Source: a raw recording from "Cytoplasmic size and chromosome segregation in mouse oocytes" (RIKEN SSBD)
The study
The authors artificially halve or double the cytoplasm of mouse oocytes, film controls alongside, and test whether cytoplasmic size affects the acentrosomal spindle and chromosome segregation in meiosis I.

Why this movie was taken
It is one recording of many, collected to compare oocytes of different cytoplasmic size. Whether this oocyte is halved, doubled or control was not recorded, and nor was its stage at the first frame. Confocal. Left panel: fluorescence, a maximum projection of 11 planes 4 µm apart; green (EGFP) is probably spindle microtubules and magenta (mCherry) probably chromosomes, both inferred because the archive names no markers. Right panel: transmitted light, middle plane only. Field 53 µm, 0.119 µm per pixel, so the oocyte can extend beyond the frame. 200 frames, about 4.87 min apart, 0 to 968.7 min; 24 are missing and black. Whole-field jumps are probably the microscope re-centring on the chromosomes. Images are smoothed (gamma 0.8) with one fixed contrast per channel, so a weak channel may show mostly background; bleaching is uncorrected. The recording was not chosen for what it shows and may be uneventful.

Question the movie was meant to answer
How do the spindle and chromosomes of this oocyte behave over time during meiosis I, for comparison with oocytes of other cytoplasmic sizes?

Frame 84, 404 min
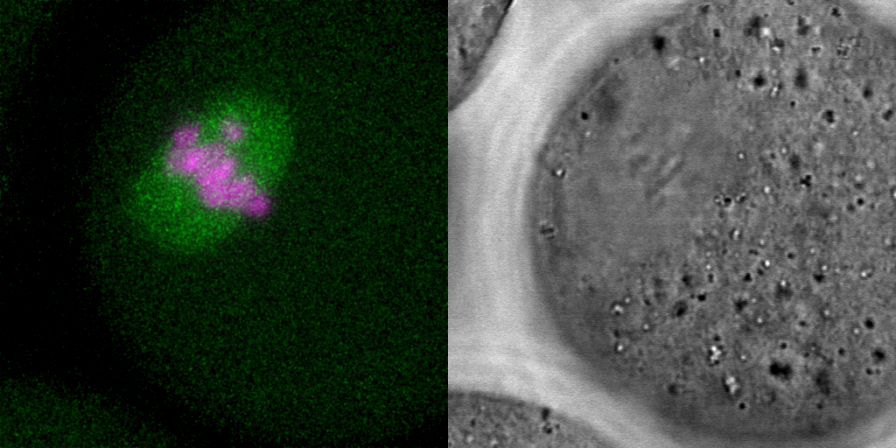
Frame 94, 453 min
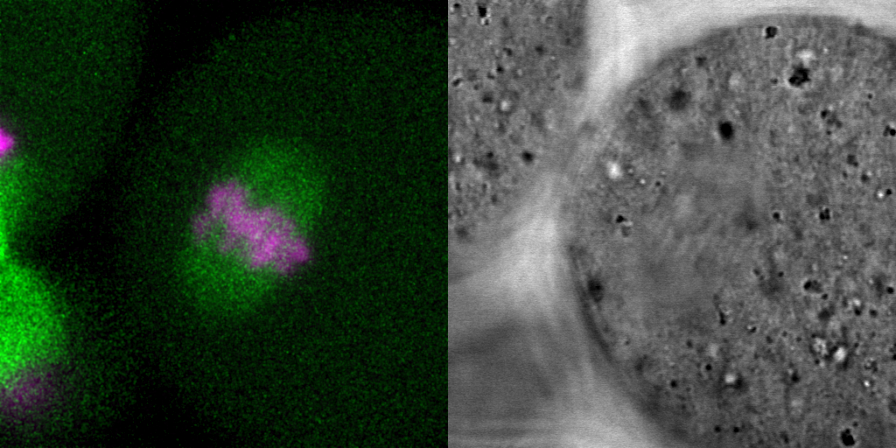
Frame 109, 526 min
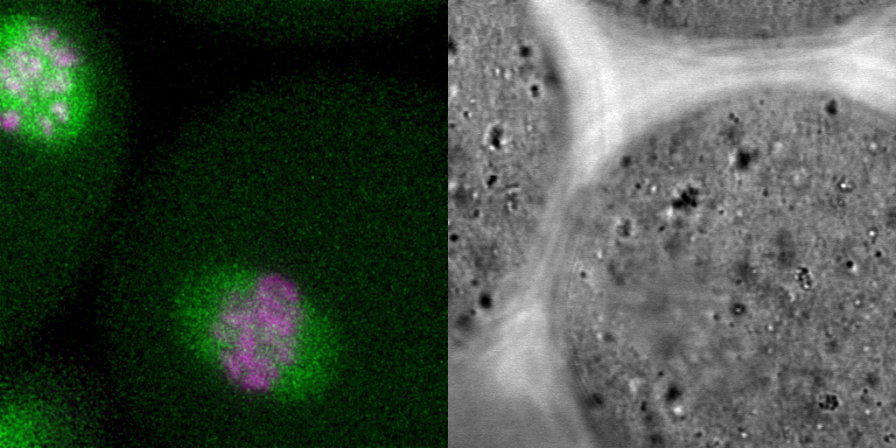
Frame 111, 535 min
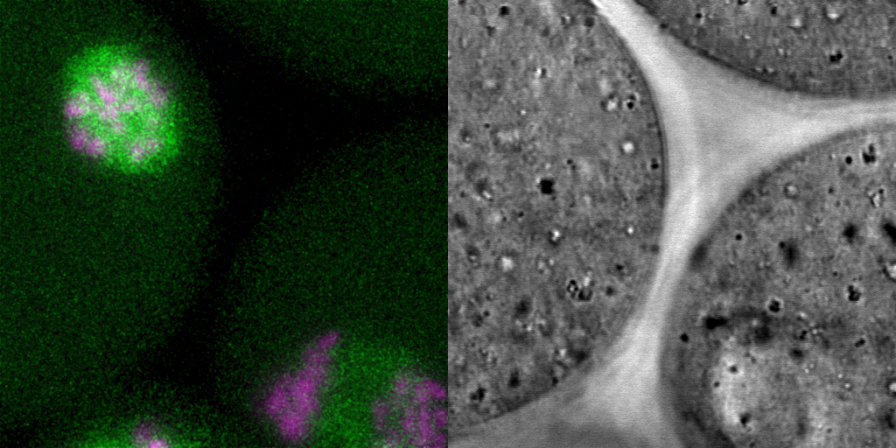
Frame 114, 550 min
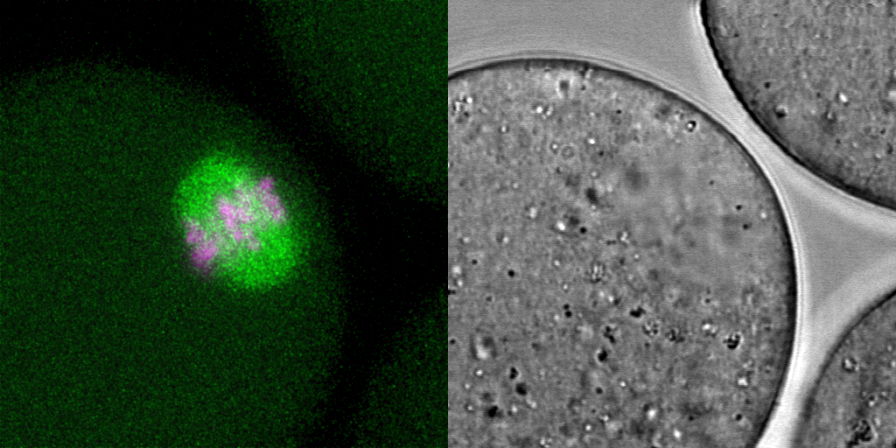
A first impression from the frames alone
Anaphase I begins off the cortex, and elongation and outward travel of the spindle then overlap. Seen: the outer set closes from about 11 to 5 µm from the cortex in 10 min. Set separation grows from about 12 to 16-18 µm, and the midpoint moves from about 17 to 13 µm. Elongation alone should leave the midpoint in place. Inference: the whole spindle is also pushed or carried outward. In a cell only about 54 µm across, elongation may cover much of the remaining distance, so a small oocyte may need little migration before anaphase. Only three time points exist, and polar body extrusion was not seen.

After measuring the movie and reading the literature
Chromosome set reaches egg edge during separation
In one mouse oocyte the chromosomes begin to separate away from the cell edge and the outer set reaches it within about 10 minutes; outward travel of the spindle at this stage is already published, and this recording cannot show that the whole spindle moved because the chromosomes leave the picture.

The test this claim needs, the spindle midpoint in 3D relative to the cell centre, cannot be run. The fluorescence is a projection, and both chromosome sets leave the field during the third time point.

What is seen is one anaphase in one oocyte. Frame 109 holds a single plate; one interval later there are two sets, 11.9 µm apart, and about 17 µm apart by frame 112. The outer set lies 9.8, 10.9 and 4.2 µm inside the fitted outline, so it approaches only in the last interval and then reaches the visible margin. Dark surface folds beside it suggest that cortical protrusion or furrowing had begun.

The reported midpoint shift from 17 to 13 µm is not secure. Both sets are whole in one of three frames. My own distances are about 14.9, 17.4 and 12.3 µm, against 16.2 to 20.6 µm for the plate in the six preceding frames. Cutting whole sets as the image edge does displaces the midpoint 3.9 µm vertically but 0.3 µm horizontally. Horizontally, registered to the gap between cells, the midpoint hardly moves until 111 and then shifts 1.5-2.4 µm outward. In that step the outer set advances 4.1-4.9 µm while the visible inner tip stays put. One-sided lengthening about a nearly fixed inner end fits as well as transport of the whole spindle. Re-centring and a probable focus change add error.

In three of three other oocytes the midpoint also ended nearer the cortex, beyond pre-anaphase scatter. However, all three plates were already approaching before anaphase, two of the series turned back slightly, and cell shape changed. None began as far from the cortex (0 of 3), and their spindles lay mostly parallel or oblique to it. Size class is unrecorded, so the link with small cytoplasm has no test.

The likeliest account is ordinary. Wei et al. 2018 showed that after anaphase onset the mouse meiosis I spindle elongates by 8.2 µm and is also propelled about 8-9 µm towards the cortex by formin-dependent cytoplasmic actin. Perpendicular spindles began with the midzone a mean 23.8 µm from the cortex, so a start at about 19 µm is unremarkable. Their 2020 study found more travel in the second five minutes than in the first. They also argued that elongation alone does not account for the advance. Cause and force are untested here.

The dataset record does not mention spindle travel in anaphase; the full paper was unavailable. Nothing measured here is new.

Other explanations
(1) Lengthening without bodily transport, mostly outward about a nearly fixed inner end: about 30%. FOR: inner tip within about 0.5 µm, outer set 4.1-4.9 µm left in 111-112. AGAINST: only a remnant of the inner set is visible, and transport is well documented in other mouse oocytes.
(2) Stage movement, focus change, projection or truncation: about 50% as a contributor to the reported 17-to-13 µm change; about 5% as the cause of the whole approach. FOR: sharpness change, unstable circle fits, 3.9 µm vertical bias from truncation. AGAINST: horizontal truncation bias is only 0.3 µm, and the outer set meets its own cell's margin.
(3) Cortex retraction or folding towards the spindle: about 30% as a contributor. FOR: folds in 112-113; 5.3 µm of oocyte shortening in the 2018 paper. AGAINST: not measurable here.
(4) Small oocytes need less migration before anaphase: about 3%. FOR: apparent diameter about 50-57 µm in frames 105-110. AGAINST: one cell, size class unrecorded, 0 of 3 others shared the distant start, and nothing measured bears on need.
Percentages for contributors overlap and are not meant to sum to 100.

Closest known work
PMC6168559 (Wei et al. 2018; opened, relevant passages read): nearest. Mouse meiosis I; after anaphase onset the spindle elongates and is also carried about 8-9 µm towards the cortex by cytoplasmic formin-mediated F-actin, causing protrusion. Differs: actin imaging and perturbations; no halved or doubled oocytes in the passages read. PMC7341875 (Wei et al. 2020; opened in part): 3D tracking, about 8-fold speed increase after onset, midzone displacement every 5 min; differs by Nampt depletion. PMC3128265 (abstract only): Spire and Formin-2 in spindle positioning. PMC3179692 (abstract only): protrusion in second polar body extrusion. Left as new: nothing measured here; only the untested cell-size idea.

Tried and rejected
Circle fits to the outline: radius varies by several µm, too unstable for small midpoint shifts. Row-wise edge detection: confused by the spindle border and folds. Registration on the gap between cells: channels agree within 7 px horizontally but differ by 25 px vertically for 111-112, so vertical displacement was not used. Midpoint height in 112: rejected after the truncation test. Following the event beyond 112: the sets leave the field.

